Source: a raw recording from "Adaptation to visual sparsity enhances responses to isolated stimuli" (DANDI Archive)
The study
The authors image genetically targeted neurons of the motion-vision pathways in the optic lobe of living, head-fixed Drosophila viewing light and dark patterns. They ask whether and how these neurons adapt to stimulus sparsity, that is, whether contrast changes are rare and isolated or dense.

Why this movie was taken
It is one of many recordings collected to compare visual responses across cell types, and was not chosen for what it shows. Mi1 neurons (ON-pathway medulla cells) of a 2-7-day-old female (+;+;R19F01_iGluSnFR) express iGluSnFR, brighter when more glutamate reaches the cells. One optical plane, 930 nm excitation. Top: fluorescence. Bottom: difference from each pixel's median in this clip (grey none, white brighter, black dimmer). This is the first 59.62 s of 15 min: 156 frames, each averaging 5 raw frames, about 0.38 s apart at the stated 13 frames/s (the file also carries a conflicting rate of 3). Averaging and smoothing hide fast or fine changes. Stimulus identity and times, and spatial scale, are not recorded. Speckle is photon noise; paired black and white edges may be tissue motion; faint stripes may be stray stimulus light. Bleaching was not corrected.

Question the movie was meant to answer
Does the glutamate signal at Mi1 neurons change during visual stimulation, and if so where, when and in which direction?

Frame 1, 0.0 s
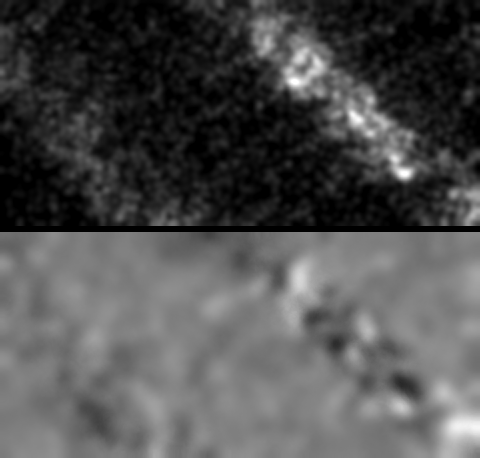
Mi1 neurons are columnar cells that carry brightness increments through the medulla, one per visual column, with arbors in several layers and cholinergic output to the ON motion detector T4. In other work, their main input, L1, is glutamatergic: light hyperpolarizes L1 and its release falls, so iGluSnFR on Mi1 arbors in layers M1 and M5 dims at light ON and brightens at OFF, opposite in sign to Mi1's own calcium, while layers M9/10 brighten weakly to both [PMC6845231]. Glutamate inhibits through the chloride channel GluClα, but Mi1 keeps its ON responses when it alone loses that channel, so parallel pathways share the sign inversion [PMC6845231]. The wider study asks whether such signals adapt to sparse or dense contrast.

The Mi1 arbors form a strongly fluorescent, clumpy band, probably one medulla layer crossing neighbouring columns, and a much fainter parallel band that may be a second layer. Neither layer can be named from this plane, and brightness reflects sensor density and focus as well as glutamate.

The strong band does not differ from its median in one direction: adjoining patches are brighter and dimmer, as a slight tissue shift would produce, while its continuation at the field edge is clearly brighter. That spot could be glutamate or displaced tissue. The faint band is slightly below its median. With no stimulus timing, this frame cannot establish rest or response.

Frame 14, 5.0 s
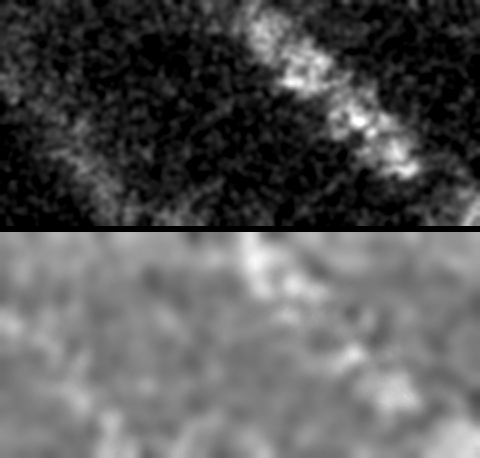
Glutamate at the Mi1 arbors of the faint layer probably falls across many columns near 4.2 s and rebounds by 5.0 s. iGluSnFR there stays near its median until 3.8 s, drops by about a quarter within one frame interval, just as the background grain nearly doubles, and stands about 15% above its median as the grain subsides. If the grain is stray stimulus light, this is the sign expected of L1: light hyperpolarizes it and release falls, then release recovers when light ends. Added light alone would not remove signal from one layer while the background stays level.

The strong layer does not share the fall. Its arbors are about 10% above their median at 4.6-5.0 s, with fewer dimmer partners than at the start, so this layer either receives different glutamate input or is dominated by focus and displacement. Its lower end has stayed above the median since about 0.8 s, which argues against one brief release there, and the field-edge continuation, bright at first, fades over these seconds. Displaced tissue, unbleached sensor early in the clip, or high tonic glutamate could explain such persistence.

A single dip and rebound needs to recur with the grain before it can be called a visual response.

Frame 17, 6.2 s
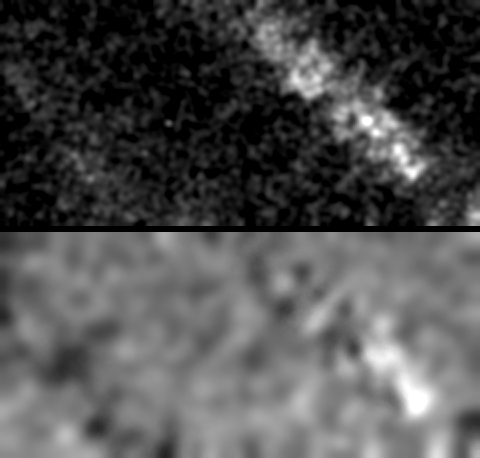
Glutamate at the Mi1 arbors of the faint layer falls again, while the strong layer's lower columns brighten at least partly by displacement. The faint layer's iGluSnFR returns from above its median at 5.0 s to about the median at 5.4 s, and by 6.2 s it is about a quarter below it along most of its length. This second coordinated loss again arrives in the frame where background grain jumps, so a visual cause through light and reduced L1 release is now more likely than at 4.2 s, although the dim, grainy layer is hard to register and movement is present.

At the lower end of the strong band, the excess sharpens at 5.4 s, gains a second focus one patch up by 5.8 s, and forms a continuous streak by 6.2 s, while the upper stretch loses its excess. The band's clumps have also moved slightly sideways and along the layer, and dimmer flanks lie beside the brighter patches. A small shift or tilt of the focal plane could therefore brighten one region while dimming another.

A local glutamate rise in just these lower columns remains possible because the medulla is retinotopic, but it would oppose the fall in the faint layer, so displacement is the simpler reading.

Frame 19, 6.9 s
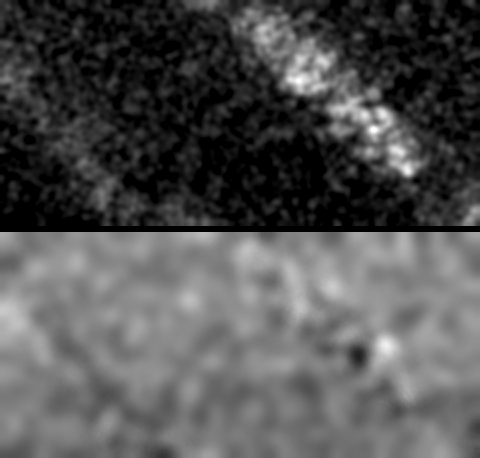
The brightening at the lower columns subsides within about 0.7 s, and its pattern now points mainly to the Mi1 arbors being displaced rather than to a glutamate pulse. At 6.5 s the excess spreads along most of the strong band but lies on one flank, with dimmer patches on the opposite flank, as expected if the layer slid sideways. By 6.9 s the lower tip has moved slightly back and most of the excess is gone, leaving one compact bright-and-dim pair partway up. A small brain movement, perhaps from muscle activity in the head-fixed fly, is the likely cause.

In the faint layer, glutamate appears to recover while the grain is still high: iGluSnFR climbs from about a quarter below its median at 6.2 s to about 15% below at 6.5 s and 5% below at 6.9 s. If the grain marks light, release falls most at light onset and then partly returns, so the input would be transient. In other work, L1 responses combine a transient with a sustained component [PMC8967382], which would fit. Graininess makes the last small differences unreliable, and the strong layer shows no matching loss.

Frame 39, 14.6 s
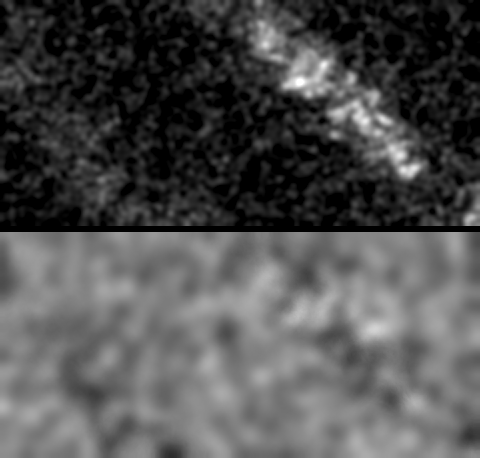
Glutamate at the Mi1 arbors of the faint layer now falls and rises repeatedly, in step with the background grain. iGluSnFR along this layer is about 20-30% below its median in grainy spells at 8.1-8.8 and 10.4-10.8 s, and less deeply below it near 12.3 and 14.2-14.6 s. It climbs above its median as the grain subsides, by about 20-30% at 9.2, 11.2 and 13.5 s; only the quiet spell near 7.3 s brings no more than a return to the median. The cycle lasts about 2.0 s at the stated frame rate.

If the grain is stray light, the fly is seeing regular light and dark phases, and glutamate follows with the sign of L1: down in light, up in darkness. Most columns of this layer take part, as a wide-field flash would produce. Other flies of this series show nearly the same grain timing, which favours the stimulus over a rhythm of the tissue.

The strong layer follows the rhythm only weakly, with small gains at 9.2 and 13.1-13.5 s. Movement clearly continues there: from 9.6 to 11.9 s its lower columns carry paired gains and losses on opposite flanks. The faint layer's swings do not follow those shifts, so movement alone explains them poorly.

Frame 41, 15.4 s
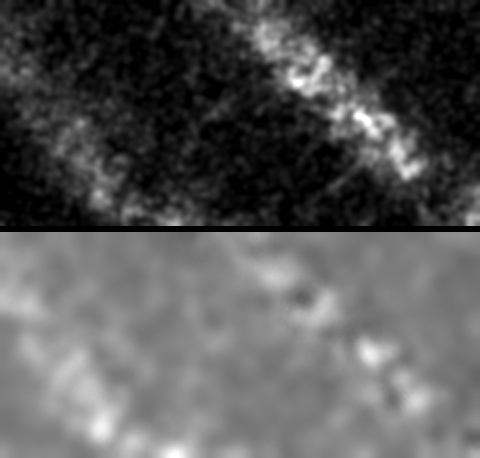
Glutamate at the Mi1 arbors rises across many columns, repeating the swings of the previous seconds. At 15.0 s the faint layer is about a fifth below its median while the background is grainy; by 15.4 s, within one frame interval, the grain is gone and iGluSnFR exceeds the median by nearly 40% along nearly the whole visible length, with almost no dimmer partner. The strong layer gains several bright patches as well, about 7% overall. Its lower tip barely moves, so sideways sliding cannot explain most of this, although small dim flanks show that some displacement remains.

A rise shared by both layers as the presumed stray light disappears fits a broad darkening that depolarizes L1 and increases its release onto Mi1. The faint layer's change is proportionally several times larger, so the two layers differ in input, in resting sensor brightness, or in both.

Thin processes between the layers, probably Mi1 axons, also become visible. They could reflect more sensor signal, but the abruptly lower background noise would reveal them anyway. The stimulus itself is not recorded, so the darkening is inferred from the grain.

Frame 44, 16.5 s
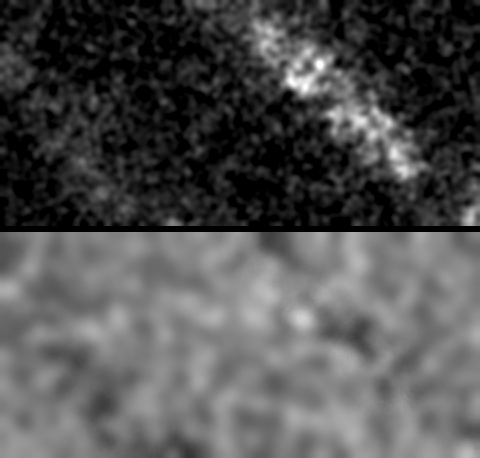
Glutamate at the Mi1 arbors falls back across the columns, ending the rise seen at 15.4 s. iGluSnFR in the faint layer is still about 20% above its median at 15.8 s, is near it at 16.2 s, and is about 20% below it by 16.5 s, so the fall is slower than the single-frame rise.

The first weakening comes while background grain is still low, and the larger loss comes as grain returns. This fits L1 release that begins to wane in darkness and then drops with renewed light, as in the preceding cycles. The waning may also be clearance: in other work, iGluSnFR signals usually outlast the sensor's own unbinding, partly because the sensor itself can delay glutamate uptake [PMC7255799].

The strong layer is less informative: at 15.8 s it carries gains on one flank and losses on the other, so movement contributes. By 16.5 s, it keeps one bright focus beside a dimmer stretch, not a uniform fall.

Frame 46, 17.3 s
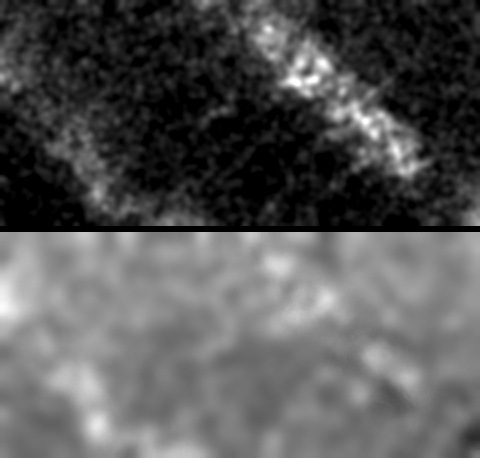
Glutamate at the Mi1 arbors surges again. At 16.9 s the faint layer is still nearly 20% below its median, and the strong layer's lower columns hold several dim patches. One frame later, iGluSnFR exceeds its median by about 30% across most of the faint layer, with little loss beside it, and by about 12% in the strong layer's upper columns. The lower columns carry gain beside loss on the opposite flank and no net rise, so displacement contributes there.

This continues the rises at 9.2, 11.2, 13.5 and 15.4 s, about 2 s apart at the stated frame rate, and the grain drops with it again. Such spacing points to a repeated stimulus, with darkening driving L1 release; rhythmic movement or focus change is unlikely to keep step with stray light in this way. Losing stray light could only lower fluorescence, and the background between the layers hardly changes, so the gain is not an imaging offset. Not every site joins: the strong band's continuation at the field edge falls below its median, perhaps by displacement.

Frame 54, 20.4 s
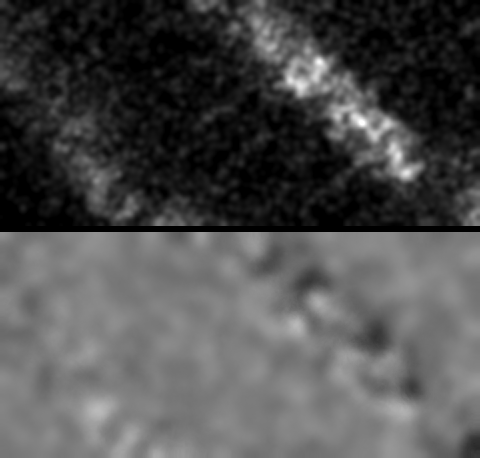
Glutamate at the Mi1 arbors of the faint layer stays raised into 17.7 s, then declines over about two seconds. iGluSnFR is about a third above its median at 17.7 s, 15% above at 18.5 s, 10% above at 18.8 s, and near the median by 20.0 s. This fall happens while the background stays quiet, unlike after 15.4 s, so returning stray light is not needed to explain it. If this is a maintained dark period, L1 release, or the glutamate it leaves behind, is largely transient.

The 2 s rhythm stops here in both signals at once. No grainy spell comes near 18.2 s, when the next was due, and no surge follows at 19.2 s, where only the faint layer's lower stretch stays slightly raised. The joint stop supports a flashing stimulus that has ended, with glutamate following it, rather than an internal rhythm.

The strong layer mainly shows displacement. At 20.0 and 20.4 s its arbors lose signal on the flank away from the faint layer and gain patches on the nearer side, so this dimming is not clear evidence of reduced L1 release.

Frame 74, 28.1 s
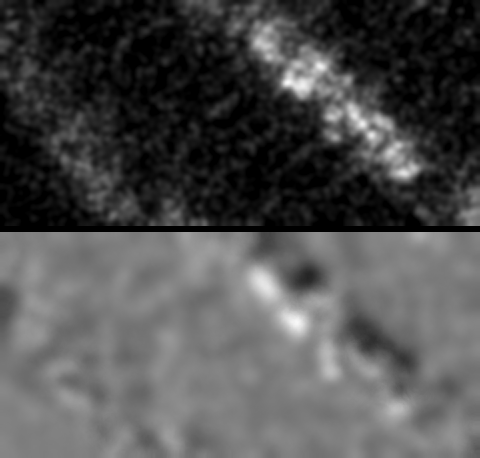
The Mi1 arbors mainly ride a tissue displacement here, with only weak signs of changing glutamate input. From 20.4 s onward, the strong layer tends to lose iGluSnFR on the flank away from the faint layer and gain it on the nearer flank. The pairing weakens around 21.5-25.4 s, apart from a clear bout at 23.1 s, and is strongest at 28.1 s. The layer has therefore probably shifted toward the faint one by a small, fluctuating amount, through brain movement; the losses do not show reduced L1 release.

The faint layer stays within about 10% of its median throughout, and the background stays quiet. With the presumed flashes over, its large swings have ended too, which is what a stimulus-driven input should do.

One candidate rise remains, at 26.9-27.7 s, when several strong-layer columns brighten first and the faint layer stands about 8% above its median, ending in a slight loss by 28.1 s. The strong layer's clumps look sharper at 26.9 s, so refocusing could explain part of it, and by 28.1 s the faint layer is mixed again.

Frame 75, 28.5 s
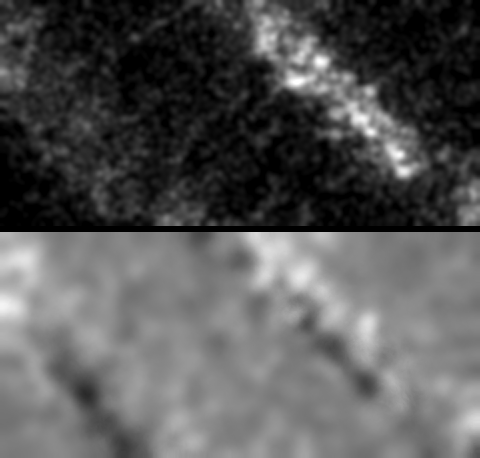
Glutamate probably rises at the Mi1 arbors of the upper columns in both layers while the tissue jumps back toward its usual position. Within one frame interval iGluSnFR at the faint layer's upper end exceeds its median by about 35%, and the strong layer's upper columns gain about 13% overall. The faint layer's middle and lower stretches are about 10% below the median, in a dim strip. A rise in the same columns of two separate layers, with the neighbouring columns still low, fits a visual event reaching one part of the retinotopic map, such as local darkening acting through L1.

Movement contributes to the detail. The strong layer reverses its flank pairing, with gains on the flank away from the faint layer and losses on the nearer one, because the shift seen at 28.1 s has ended. The dim strip also has gains on the side facing the strong layer, as displacement would give, and the strong layer's lower tip barely moves. The fast reversal suits a brief body or muscle movement, though none is recorded.

Displacement alone explains the net upper gain poorly, because the arbors are now close to their usual place.

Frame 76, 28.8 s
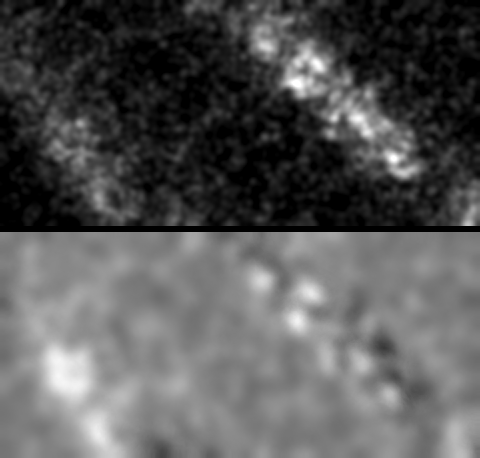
Glutamate at the Mi1 arbors of the faint layer now rises in the middle and lower columns, one frame after the upper ones, so the rise is probably travelling along the retinotopic map. The stretch that was dim at 28.5 s holds a compact, strong iGluSnFR gain, more than 50% above its median, continuing more weakly below it, with only a small dim patch nearby. The upper-end patches are moving down and weakening at the same moment. A moving light-dark edge or bar would darken neighbouring columns in turn and raise L1 release in the same order.

The tissue also swings back toward the faint layer. The strong layer's lower columns reverse their pairing within one frame interval, with gains on the flank facing the faint layer and losses on the other, while its upper columns separate into distinct clumps that exceed their median. The strong layer therefore says little about glutamate here beyond a small net gain in its upper columns.

A return to focus could help the faint layer brighten. However, the gain persists when the shift is allowed for, and focus change would not readily move a bright stretch from column to column.

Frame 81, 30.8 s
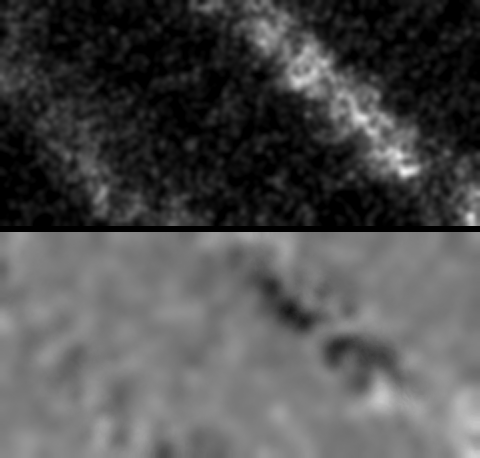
The travelling glutamate rise passes out of the middle columns and lingers at the lower end, after which the Mi1 arbors mainly lose focus. The faint layer's middle stretch falls from more than 50% above its median to about 12% by 29.2 s, while its lower stretch stays about 20% above until 30.0 s. A bright stretch that leaves one set of columns within a frame fits a stimulus that moves on, whereas the slower decline after 17.7 s followed the end of flashes seen by all columns.

The strong layer is mostly above its median at 29.6 s, near it at 30.0 s, dims in a crescent in the upper columns at 30.4 s, then dims along much of its length at 30.8 s, by about 6-9%. Light hyperpolarizing L1 could reduce release in this way. However, the clumps are at their least distinct so far, the upper losses lie on the flank facing the faint layer, the faint layer is only near its median, and the field-edge continuation stays bright. Tilt or defocus is therefore the better explanation, and a field-wide drop in glutamate is not supported.

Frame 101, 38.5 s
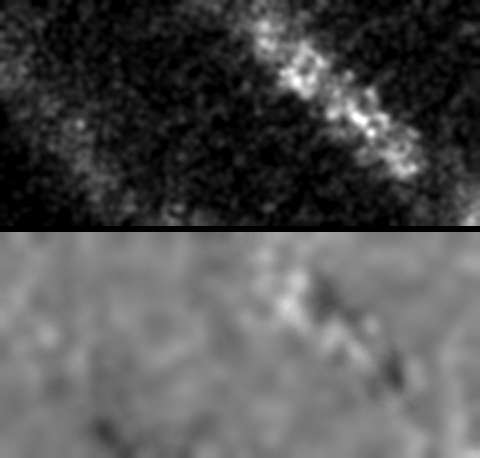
The Mi1 arbors mainly keep shifting and deforming with the tissue here, without a large glutamate change shared across the layers. The strong layer's broad loss at 30.8 s is gone by 31.9 s, replaced by small adjoining gains and losses that move among columns. By 38.5 s, iGluSnFR in its upper columns is above the median on the flank facing the faint layer and below it on the other, as displacement toward the faint layer would produce. The 30.8 s fall therefore looks less like reduced L1 release, although a brief one remains possible.

The faint layer gains only patchily, by less than a fifth, around 32.7 and 36.5-36.9 s, and no surge like the earlier ones occurs. At 38.5 s its lower columns are about a quarter below their median and its middle ones about 10%, while the upper end is unaffected, and background grain edges up slightly. That may be light reaching the lower columns first and reducing L1 release there, though the change in grain is small.

Thin processes, probably Mi1 axons, reappear at 34.6 and 35.8 s without a layer-wide rise, so their visibility at 15.4 s was weak support for glutamate and may depend on focus or background.

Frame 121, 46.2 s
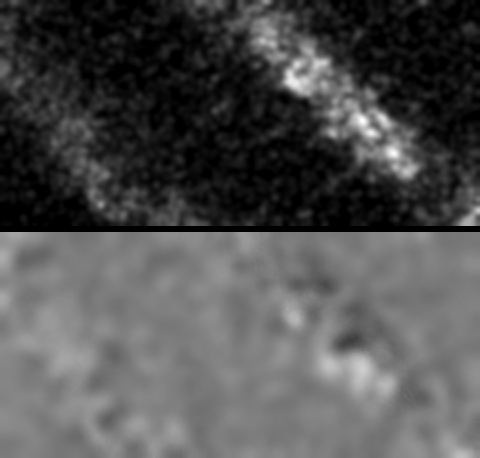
Glutamate at the Mi1 arbors surges again, and in the faint layer the rise travels along the columns, this time from the lower end upward. After a shallow dip across its columns at 38.8 s, iGluSnFR first rises at the lowest columns at 39.2 s, exceeds its median by almost half in the middle and lower columns at 39.6 s, and peaks more than half above it in the upper columns at 40.0 s. The layer-wide mean is about as large as at 15.4 s, but local columns go higher. A dark edge, or the trailing edge of a bright bar, crossing the visual field would raise L1 release column by column in this way.

The strong layer's upper columns gain about 20% at 39.2 s, before the faint layer's upper end, and the layer is displaced and sharp then, so its timing is less trustworthy. That shift does not explain the faint layer's sequence.

By 41.2-41.5 s both layers sit slightly below their medians. Weak patches at 43.5-46.2 s stay small, up to about a quarter in single stretches. Meanwhile the strong layer's paired gains and losses reverse at 42.3 s and reverse again by 46.2 s, mainly reporting tissue movement. Thin processes, probably Mi1 axons, are visible at 43.5 and 45.0 s without a surge, so they remain poor evidence for glutamate.

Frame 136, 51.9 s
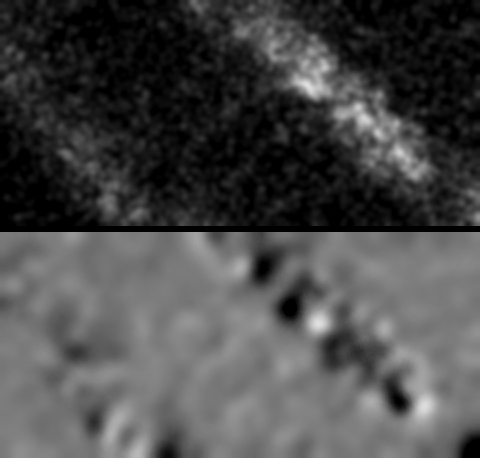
Glutamate surges once more at the Mi1 arbors and again travels from the lower columns upward, before the largest brain movement so far overwhelms the signal. At 46.9 s the faint layer is near its median; at 47.7 s iGluSnFR is about 50% above it at the lower end and the strong layer's lower columns gain nearly 20%. At 48.1 s the faint layer's middle columns stand about 75% above the median, and at 48.5 s its upper end (more than 40%) and the strong layer's upper columns (about 15%) peak while the faint layer's lower end is already below its median. Matching columns of both layers brightening in order is hard to explain by displacement, and fits a moving edge that darkens successive columns and raises L1 release.

Most of this is gone by 49.2 s, but a second, broader rise of about 15-30% fills the faint layer from 49.6 to 51.2 s, perhaps a later part of the stimulus.

By 51.9 s the strong layer's lower tip has slid farther along the layer, the arbors look blurred, and strong losses sit beside gains. The faint layer carries paired changes too, and the field-edge continuation has mostly left view. Unlike the earlier tilts, this looks closer to whole-tissue sliding, so these losses do not show reduced L1 release.

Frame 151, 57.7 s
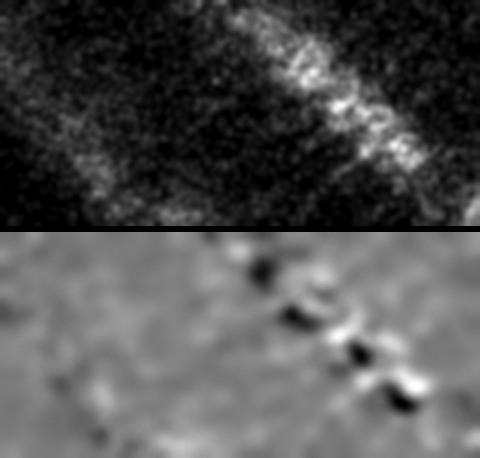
Glutamate at the Mi1 arbors of the faint layer probably falls across all its columns for about two seconds and then recovers in a wave from the upper end downward. From 53.8 to 55.8 s iGluSnFR is about a quarter below its median along the whole layer, while background grain rises slightly, as light reducing L1 release would produce. At 56.9 s the upper columns are about 30% above the median while the lower end is still 30% below; at 57.3 s the lower columns exceed it and the upper ones have returned. This ordered recovery fits darkness sweeping across the retinotopic map.

The 51.9 s movement complicates the dip, since a smaller loss began with it and some displacement or defocus remains. The field-edge continuation is back by 53.1 s, so the slide along the layer was brief. A sideways offset remains: through 57.7 s the strong layer tends to lose signal on the flank facing the faint layer and gain it on the other. Its net loss, deepest near 53.8 s, started with the slide and is therefore less informative about glutamate.

At 57.7 s the faint layer is near its median again, and the strong layer's clumps and a thin process, probably an Mi1 neurite, look sharper, so refocusing probably contributes to its gains.

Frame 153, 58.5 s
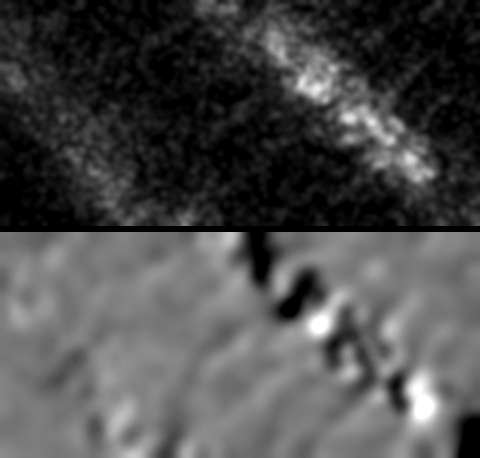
The Mi1 arbors are carried along their layer by another brain movement, so this interval gives no clear evidence of changed glutamate input. The slide builds over two frame intervals: by 58.1 s the strong layer's clumps have begun to move toward its lower tip and the field-edge continuation is leaving view, and by 58.5 s the tip has advanced farther and the continuation is gone. A separate piece of arbor enters at the opposite edge. Upper clumps and tip travel similar distances, and the faint layer's lower patches shift compatibly, which fits nearly rigid sliding better than tilt.

The iGluSnFR loss in the upper columns and the strong gain at the tip are therefore mostly displacement, not L1 release falling in some columns and rising in others. The faint layer shows only mixed patches, without a layer-wide surge, though movement could hide a small one. This repeats the 51.9 s slide, probably from body or muscle activity, although no behaviour was recorded.

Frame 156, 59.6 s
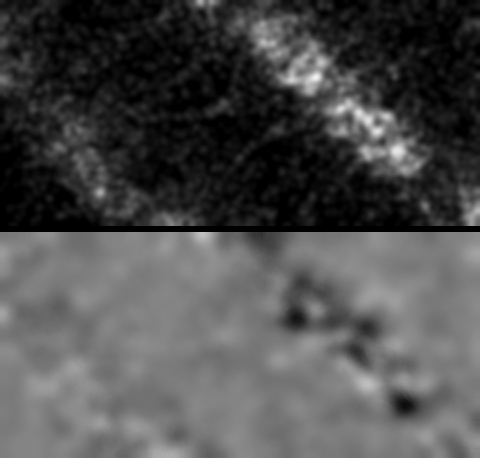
The Mi1 arbors slide back toward their usual position within about 0.8 s, about as quickly as they slid away, with no clear glutamate event. The lower tip retreats and its iGluSnFR gain shrinks at 58.9 s, then turns to loss by 59.2 s as the field-edge continuation returns, so these opposite changes mostly trace displacement.

By 59.6 s losses outweigh gains in the strong layer but form separate patches rather than a uniform fall. The loss has persisted since the 51.9 s slide, began abruptly, and accompanies less distinct clumps, so a changed focal depth fits better than bleaching or reduced L1 release. The faint layer is close to its median, with only weak, patchy gains. Thin processes, probably Mi1 axons, reappear against a quiet background without a surge, so they follow low noise rather than glutamate.

Across this minute, the faint layer carries the clearest glutamate signals: regular falls and rises in step with background grain until about 17.7 s, then rises that travel along the columns near 28.5, 39.6, 48.1 and 57 s, and a longer fall at 53.8-55.8 s. No stimulus log accompanies the movie, so the link to light rests on the grain.

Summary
Mi1 neurons carry brightness increments to the ON motion detector T4. In other work, L1 releases glutamate onto them in darkness, so iGluSnFR on Mi1 arbors in layers M1 and M5 brightens at OFF and dims at ON [PMC6845231]. GluClα contributes to the sign inversion, but not at this synapse alone.

Here the Mi1 arbors form a strong layer and a fainter one. From about 4 to 17.7 s, glutamate in the faint layer falls and rises in a cycle of about 2.0 s: down in frames with high background grain, probably stray stimulus light, and up as the grain subsides (9.2, 11.2, 13.5, 15.4, 17.3 s). Both rhythms stop together. Later, rises travel along the faint layer: downward from its upper end near 28.5 s, upward at 39.2-40.0 and 47.7-48.5 s, and downward at 56.9-57.3 s, the last after a two-second fall in all columns.

The strong layer follows these changes only weakly. Brain movement dominates it: paired gains and losses on opposite flanks, abrupt reversals at 28.1-28.8 s, and slides along the layer at 51.9 and 58.1-58.5 s.

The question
Yes: glutamate at Mi1 arbors changes, mainly in the faint layer and in both directions. It is about 30% of resting brightness higher in quiet than in grainy frames, decreasing with presumed light and increasing with presumed darkness, the sign expected of L1. The contrast between 15.0 and 15.4 s shows this best; at 48.1 s the middle columns rise by about 75%. These changes survive allowance for tissue shift, and the background between the layers does not share them.

No stimulus log exists, so timing comes from grain. Four other flies show nearly the same grain rhythm; the glutamate swings are clear in two, weaker in a third and not evident in the fourth. One of the clear ones also repeats the travelling rises in the same order. In a fly expressing a calcium sensor, Mi1 calcium rises near 37-40, 46-49 and 53-58 s, close to when glutamate falls before its later rises, as sign inversion predicts. The strong layer's losses at 30.8 and after 51.9 s fit defocus or displacement. Adaptation to sparsity cannot be judged from this minute.

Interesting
1. The travelling rises suggest a moving bar or edge crossing the retinotopic map, with two directions of travel. Matching columns of both layers brighten in order at 47.7-48.5 s. Confidence: high that the rise travels, moderate for the stimulus. Test: align unaveraged frames to the stimulus log and map each column's receptive field.

2. The faint layer responds several times more strongly, in proportion, than the strong one. Its arbors may receive more L1 input, or the strong layer may hold more resting sensor or receive other glutamate. Thin processes run on past the strong layer but not visibly past the faint one, which would suit M1 for the faint layer and M5 for the strong one, a guess. Confidence: high for the difference, low for its cause. Test: co-label L1 terminals and silence L1.

3. The input looks partly transient: after 17.7 s the excess fades over about two seconds with no return of grain, and at 6.2-6.9 s the loss recovers while grain stays high. Release may adapt, or the sensor may slow clearance [PMC7255799]. Confidence: moderate for the time course, low for the cause. Test: vary flash duration and perturb glial glutamate uptake.

